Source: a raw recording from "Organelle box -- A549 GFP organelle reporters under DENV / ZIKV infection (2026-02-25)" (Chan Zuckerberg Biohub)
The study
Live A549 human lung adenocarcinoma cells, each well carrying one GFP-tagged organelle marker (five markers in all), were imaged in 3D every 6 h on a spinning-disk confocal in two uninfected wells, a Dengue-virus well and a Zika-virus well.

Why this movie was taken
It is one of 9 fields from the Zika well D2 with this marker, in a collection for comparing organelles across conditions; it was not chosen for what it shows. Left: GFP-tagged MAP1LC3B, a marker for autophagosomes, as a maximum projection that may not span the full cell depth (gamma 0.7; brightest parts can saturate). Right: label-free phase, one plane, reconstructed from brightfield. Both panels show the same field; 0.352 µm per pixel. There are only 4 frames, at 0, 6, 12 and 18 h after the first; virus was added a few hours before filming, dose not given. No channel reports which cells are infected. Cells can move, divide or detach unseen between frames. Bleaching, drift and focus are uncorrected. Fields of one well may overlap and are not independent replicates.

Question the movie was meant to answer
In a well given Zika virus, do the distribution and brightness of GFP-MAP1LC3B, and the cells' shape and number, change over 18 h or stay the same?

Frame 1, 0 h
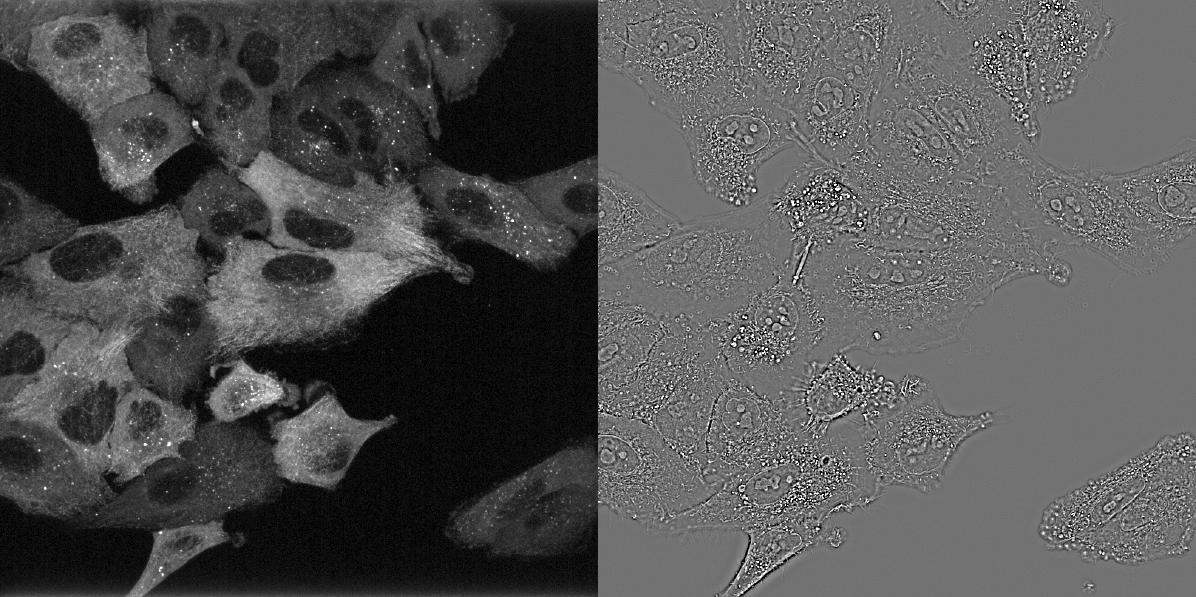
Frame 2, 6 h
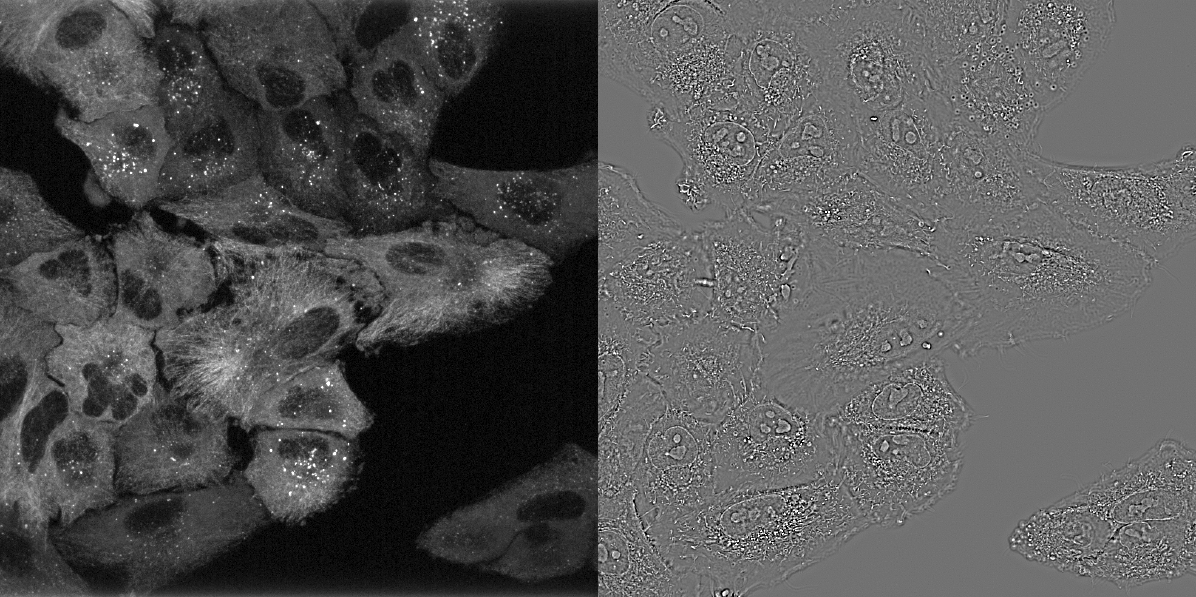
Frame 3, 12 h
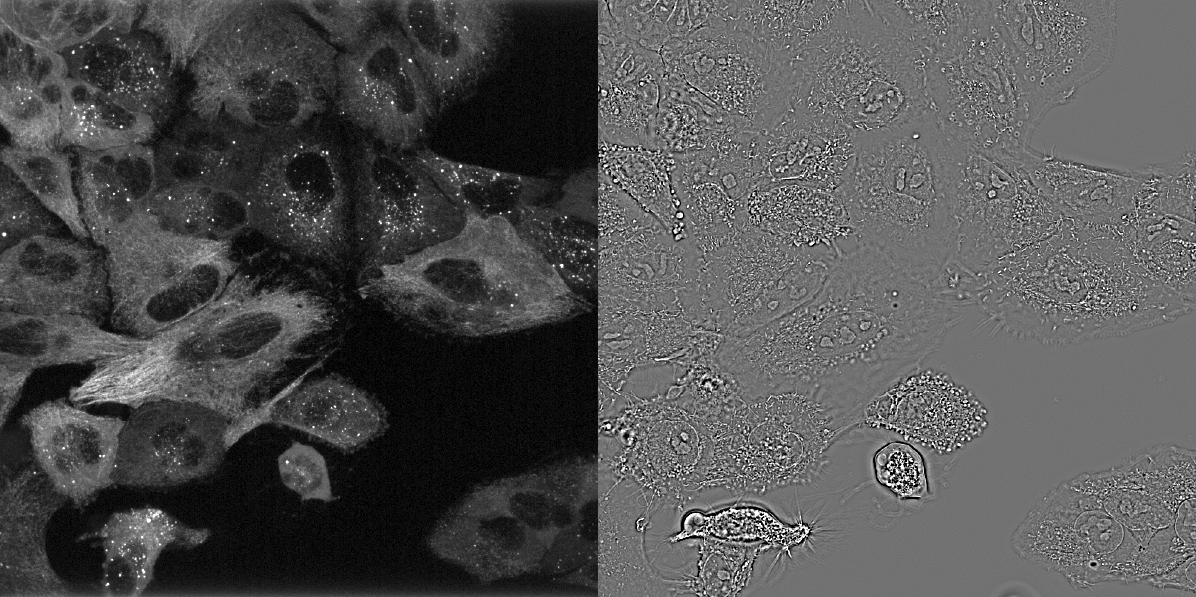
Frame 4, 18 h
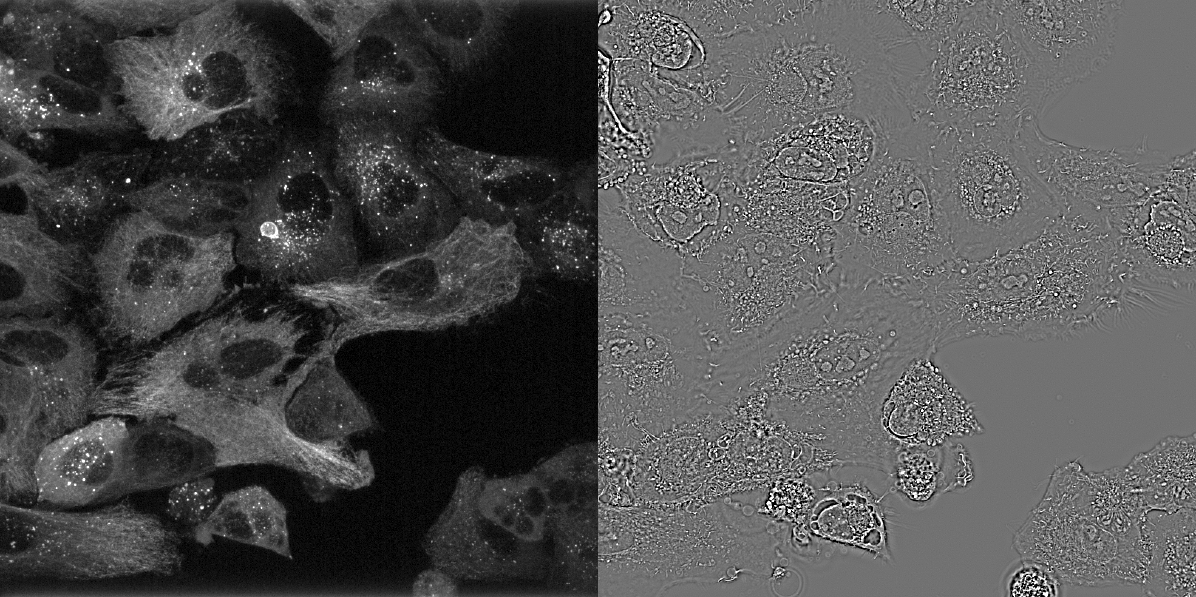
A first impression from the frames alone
Cells with sharply outlined nuclei and granular zones seem to be the ones with the lowest diffuse LC3. Matching the two panels by position at 18 h, the most strongly outlined, granular nuclei in phase fall mainly on cells whose diffuse LC3 is dim, with small puncta remaining. The bright fibrous cells have ordinary phase contrast. The dimming is therefore uneven between neighbours, which uniform bleaching would not produce. If these are infected cells, the soluble reporter pool could be falling because Zika suppresses host translation, because LC3-I is being lipidated, or because the cells are thicker or stressed. The notes describe the dimming and the granular zones separately. Linking them in single cells would give a possible label-free infection readout. The match is by eye, in few cells, and cells with low expression from the start could give the same picture.

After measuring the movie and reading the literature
Damaged-looking Zika-well cells lean dimmer, weakly
In one Zika-treated well at 18 h, 20 of 29 cells that looked damaged without any stain had less diffuse green autophagy marker than the typical ordinary cell in their field, a weak lean that is not significant in the main movie alone and cannot show which cells are infected.

What is missing comes first: no channel marks infection, there is one Zika well, and my cell labels were made with both panels in view. In the main movie alone the proposed link is not significant.

The reader's key example is real. At 18 h the cell above the large punctate one has a hard nuclear rim and coarse grains, and its diffuse GFP-LC3 is about 0.04, against 0.11 in the neighbour and 0.17-0.42 in fibrous cells. Two more rimmed cells are dim. But a vacuolated cell is fairly bright and several smooth cells are dim. By count, 4 of 7 altered cells here lie below the ordinary median; with two other Zika fields it is 20 of 29. Pooled perinuclear rings give a lower rank (0.364, nominal p=0.002) and two uninfected fields lack the trend. Discs over the nucleus show nothing, removing field Z8 leaves p=0.057, and the main movie at 12 h has no such link. A Dengue field without such damage has a negative tile correlation. So the projection, cell geometry and choice of region could have produced part or all of the weak correlation.

Firmer is the field-level change. Very rough phase reaches 9-24% of cell area in three Zika fields at 18 h, and under 2% in the two uninfected and one Dengue field. Median diffuse GFP falls 21-30% from 6 to 18 h only in the Zika fields; from 0 h the fall is 5-22%. Bleaching common to all wells does not explain this, but a well effect could.

The two changes need not share cells. Of tracked cells in the main movie, 3 of 3 altered ones dimmed from 12 to 18 h, but so did 6 of 7 ordinary ones. In Z8, the group that later looked worst was already mostly dim at 0 h. The best account is late damage in the Zika well over unequal starting expression, with real reporter loss in some cells.

Mechanism is untested. Shutoff is reported for Zika in A549 (PMC8265652) and contradicted by another A549 study (PMC10653888). Lipidation gets no support, since puncta did not follow phase roughness. Zika vacuolization (PMC7508361) and label-free tracking of infected cells for another virus (PMC11166935) are known. What is left as new is a weak per-cell pairing, far from an infection readout. Blind segmentation of all 9 Zika and 18 uninfected fields, ideally with antigen staining, would settle it.

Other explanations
1) Low expression from the start. For: in the Z8 cluster that later becomes strongly outlined, 2 of 3 patches were 0.073 at 0 h against a field median of 0.121 (third 0.139), and it looks dimmer than its neighbours from the first frame; cells in every well vary several-fold. Against: pooled ring result survives removing it (p=0.019), though not clearly removing Z8 (p=0.057). Main cause of the link: 0.35.
2) Geometry, projection and segmentation. For: the effect exists only with rings; vacuoles and shrinkage remove GFP-filled area; the projection may miss part of the cells. Against: the clearest cell is dim at all four patches. Main cause: 0.25, and it adds noise throughout.
3) Dying cells leaking soluble GFP. For: rounded granular body (190,495) at 0.017. Against: several dim cells are spread with visible nucleoli. Contributing: 0.3.
4) Host translation shutoff. For: PMC8265652, A549 with Zika, 24-72 h. Against: PMC10653888 finds none in Zika-infected A549. No unrelated reporter. Contributing: 0.2.
5) LC3-I lipidation. Some dim cells keep puncta, but puncta area did not follow phase SD (rho 0.08, 0.01, -0.13). Contributing: 0.15.
6) Well or focus effect. Only one Zika well; my focus check returned no values. Cannot be excluded: 0.15.

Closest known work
Nearest opened: PMC8265652 (passages). Zika in A549: host translational shutoff with late lysis, measured in bulk; same virus and cell line. About half of live cells stayed uninfected. It has no per-cell pairing of an LC3 reporter with phase in the passages read.
PMC10653888 (opened, passages): Zika-infected A549 show no translation arrest and more puromycin signal than bystanders at 48 h, against the shutoff account.
PMC5225315 (opened, passages): flavivirus translation repression; single-cell puromycin loss with Dengue in Huh7.
PMC7508361 (opened, passages): Zika causes paraptosis-like vacuolization, nuclear alterations and lower protein synthesis in myoblasts; cites Monel 2017.
PMC11166935 (opened, passages): label-free tracking of organelles in SARS-CoV-2-infected cells.
PMC7381349 and PMC5977252 (search entries only, not opened): organelle reorganization in Zika-infected cells; LC3-II and LC3 dots in HUVEC.
What is left as new: only the weak per-cell pairing of diffuse GFP-LC3 with label-free damage, not found in these searches.

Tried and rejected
Tiles: mixed signs. Watershed cells: main p=0.12, with errors. Discs over the nucleus: no effect, positive in main at 0 and 12 h and in uninfected field 2 (+0.39, p=0.035; +0.45, p=0.014). Rough-area comparison: little or no difference. Tracked patches: ordinary cells fall too; values vary with placement, and two Z8 patches at 0.023-0.024 probably miss the cell body. Focus check: no values. Uniform bleaching is rejected only for field-level dimming. Blind relabelling and antigen staining: not done.

